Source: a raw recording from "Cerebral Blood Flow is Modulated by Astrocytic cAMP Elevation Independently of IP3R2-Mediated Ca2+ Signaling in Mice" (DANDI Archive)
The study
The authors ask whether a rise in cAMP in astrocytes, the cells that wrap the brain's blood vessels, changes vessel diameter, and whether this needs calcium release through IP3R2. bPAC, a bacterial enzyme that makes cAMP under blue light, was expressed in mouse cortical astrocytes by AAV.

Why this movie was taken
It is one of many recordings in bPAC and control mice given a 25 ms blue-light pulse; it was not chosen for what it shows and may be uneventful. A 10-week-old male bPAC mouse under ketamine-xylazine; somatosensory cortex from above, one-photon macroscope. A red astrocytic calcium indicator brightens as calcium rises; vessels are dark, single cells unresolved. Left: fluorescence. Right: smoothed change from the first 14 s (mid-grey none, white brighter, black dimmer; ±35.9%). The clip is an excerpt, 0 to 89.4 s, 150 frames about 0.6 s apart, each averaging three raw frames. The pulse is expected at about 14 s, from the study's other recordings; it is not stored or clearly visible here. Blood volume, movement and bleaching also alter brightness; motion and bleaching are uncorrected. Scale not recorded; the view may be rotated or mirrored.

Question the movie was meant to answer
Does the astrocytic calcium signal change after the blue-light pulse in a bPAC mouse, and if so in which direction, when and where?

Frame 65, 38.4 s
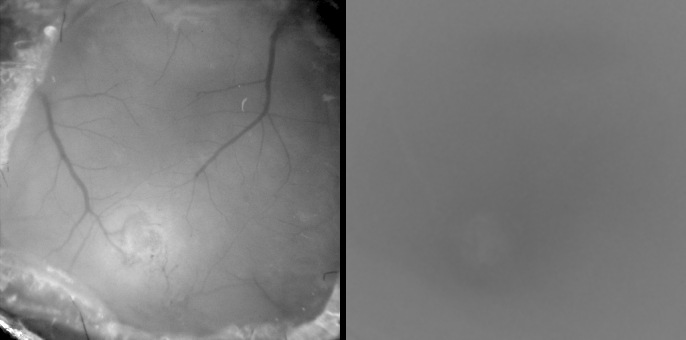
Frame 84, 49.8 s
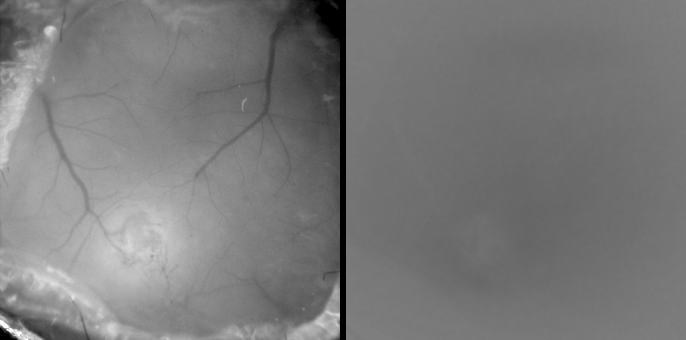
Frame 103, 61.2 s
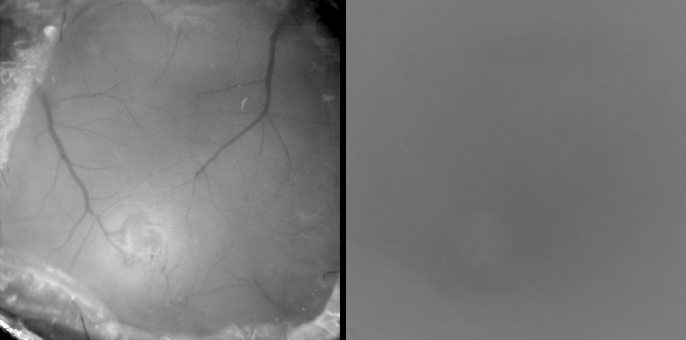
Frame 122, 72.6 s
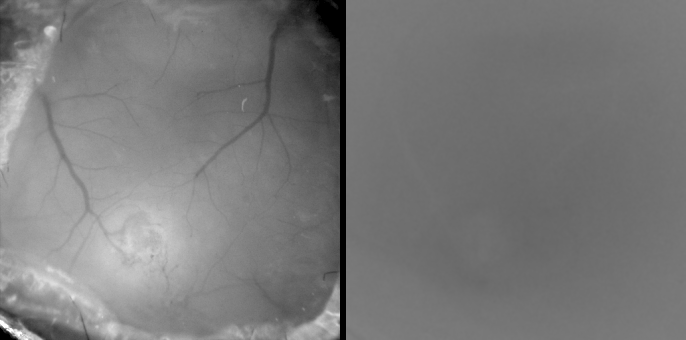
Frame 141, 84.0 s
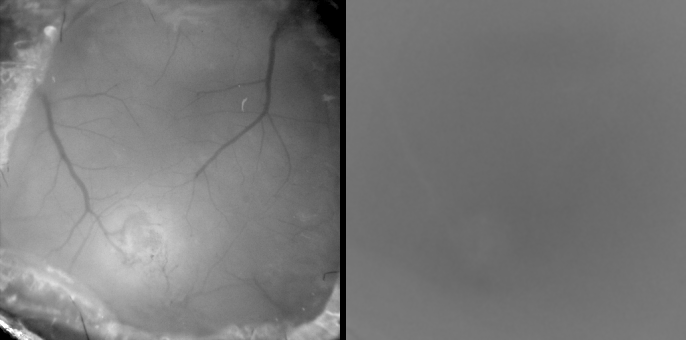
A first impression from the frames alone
Sustained dip spares the same places as the rise, so it may be carried by the indicator more than by blood. Frames: the core gains just over half as much as the strongest tissue at 19.2 s (just under a fifth against about a third) and later dims about 2% less than tissue near 7% low. The left-hand trunk also shows both smaller gain and smaller dimming. Inference: tissue with a larger share of constant, calcium-insensitive background would scale down both the rise and the dip. Absorption by extra capillary blood would instead dim background and indicator together, so it would not spare the core unless the core is also poor in capillaries. This shifts some weight toward a lasting change in the indicator, either calcium below rest or another influence. One candidate not in the notes is acidification: calcium extrusion through Ca/H-exchanging pumps and cAMP-stimulated glycogenolysis and glycolysis can acidify astrocytes, and many red calcium indicators dim at low pH. The pH idea is a guess; clipping and bleaching limit the comparison.

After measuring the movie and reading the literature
Later dimming mirrors the earlier flash, place by place
In 4 of 4 recordings from what look like two mice, a light pulse that makes cAMP in astrocytes gave a bright flash and then at least 50 s of slight dimming, deepest where the flash was strongest; whether calcium or blood causes the dimming is untested.

What could not be tested comes first. No calcium-insensitive fluorophore, haemoglobin image or pH sensor is available, so the cause is open. The proposed test of one scale factor could be run and failed in the main movie when the clipped peak is avoided: R2 through the origin 0.43 and 0.42.

After the expected pulse, this mouse's astrocytes brighten by about 25%, then fall below their starting level and stay there. The first reader noticed that places which brightened least also dimmed least. That is correct. The bright core dims 4.9% against 6.1% around it. Rise and dip maps match in 4 of 4 bPAC recordings (r=-0.91 to -0.96), which vessel patterns show to be two fields, probably two mice. Two of two controls, female and a week older, show only slow fading. The match survives raw counts with separate baselines, removal of starting brightness, control bleaching and smooth gradients, and a shifted-map null, so smoothing or shared division did not create it.

The core sits near the line fitted without it, better by early rise (predicted -3.7%, observed -3.6%) than by area (-4.0%). But its ratio to the ring moves from 0.73 on the rise to 0.81 in the early dip and higher later. Constant background dilution alone would hold it fixed. The core was seen in one mouse only.

The inference that sparing favours the indicator over blood is weaker than stated. Blood changes triggered by local cAMP would be strongest in the same tissue. Nor must blood dim background and indicator together: published widefield haemodynamic signals were greatly attenuated without a fluorophore (PMC12119086). Trunk sparing appears mildly in control bleaching and could come from a fixed offset of about 3,000 counts (inference); one main-movie trunk is spared less in the dip than in the rise. The core may simply respond less.

One measurement helps the indicator modestly: trunks do not widen in the dip, while injected widenings of 2-5% are detected. Capillaries and oxygenation remain untested.

The dip eases from -3.8 to -3.1% after bleach correction in the main movie; the excerpt stops at 89 s. Acidification is possible but untested. The source paper was not readable, so it may already plot this dip. My view: the pattern is real in these recordings and absent in two controls; mainly indicator 45%, mainly blood 30%, mixture 25%. New, as far as found, is the matched map, not its mechanism.

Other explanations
1. Blood volume or oxygenation (30% as main carrier). For: the study's title says astrocytic cAMP modulates blood flow; haemoglobin absorbs 560 nm light (established knowledge). Published GFP widefield haemodynamic signals were greatly attenuated without a fluorophore, so blood need not dim background and indicator together. Against: no trunk widening in 2 of 2 bPAC mice, with about 2-5% injected widening detectable. Artery or vein is unknown; capillaries and oxygenation untested.
2. Additive camera offset or stray light explains trunk sparing (60%). A level near 2,500-3,300 counts gives ratios of 0.92-0.93 (my arithmetic on). Dark level not recorded. Cannot explain the core, brighter than its ring (9428 vs 8958).
3. Core truly responds less (injection-site damage), rather than carrying more constant background. Not excluded; predicts the same maps for indicator or blood. A slower pre-pulse fading in the core (-0.019+-0.008 vs -0.028+-0.008 %/s) is not significant.
4. Bleaching alone: rejected; controls reach only -1.2% at 38-50 s. It supplies about a quarter of the raw dip then, nearly half late.
5. Blue-light photoswitching: gives a calcium-independent transient increase in mApple indicators. No such rise in 2 of 2 controls; indicator identity not recorded. <5%.
6. Acidification: untested here, about 10% (overlaps the indicator share).
7. Sex or age difference between bPAC and control mice: not excluded as a modifier, unlikely as the cause.

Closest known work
Nearest opened: PMC12119086. Blood occlusion changes GFP fluorescence; in its two-photon neurons the response does not differ with expression level; in widefield it is greatly attenuated without fluorophore. Same: haemodynamic confound. Differs: neuronal GFP, behaviour, no bPAC. What is left as new: a lasting dip after a cAMP-evoked astrocyte signal whose map follows the rise, in two mice, cause open.
PMC10487464 (opened by search terms): astrocyte Opto-alpha1 stimulation, about 30 s calcium elevation, little arteriole dilation. Differs: Gq not cAMP; no undershoot passage matched.
PMC4468581 (opened by search terms): ChR2 astrocyte stimulation raises CBF locally. Differs: no calcium map.
PMC4846379 (opened by search terms): red indicators, mApple photoswitching. Differs: no astrocyte dip.
PMC5290324 (abstract only): light itself dilates vessels in naive mice. Controls here show no dip.
PMC5953330 (abstract only): cAMP and astrocyte glycolysis; no pH test of an indicator seen.
No paper found compares a post-bPAC dip with the rise pixel by pixel.

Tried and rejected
Motion: <=0.04 px. Bleaching alone: controls too shallow. Shared denominator: raw counts with separate baseline frames still give r=-0.93 to -0.98. Broad dome as sole cause: correlation survives a smooth surface and shifted-map null. High-pass r was weak (-0.12, -0.44) in rec_16130016 when the rise window fell before its slower rise; with frames 34-37 it is -0.81.
Projection, averaging, excerpting: three-frame averaging and smoothing blur edges and can inflate r, but cannot make a dip in bPAC movies alone; the shifted-map null allows for smoothing. The left-panel counts agree with the right panel, though both come from 8-bit exports. Peak clipping affects the area fits, so unclipped windows are reported. The excerpt ends at 89 s of a 320 s recording, so full duration and recovery are unknown. One-photon imaging mixes depths, so a superficial background cannot be separated.
Trunk sparing as test of carrier: rejected; control bleaching also shows mild sparing (0.95-0.96). Trunk path in control rec_16130012 first failed (negative depth), re-traced for; its width result is not used. Near-zero early trunk ratios in rec_16130027, rec_16130016 and controls are noise. pH: a check returned no passage, so no pKa is cited. The bPAC mouse count was first read from 'another subject id' as larger; vessel matching corrected it to two fields.

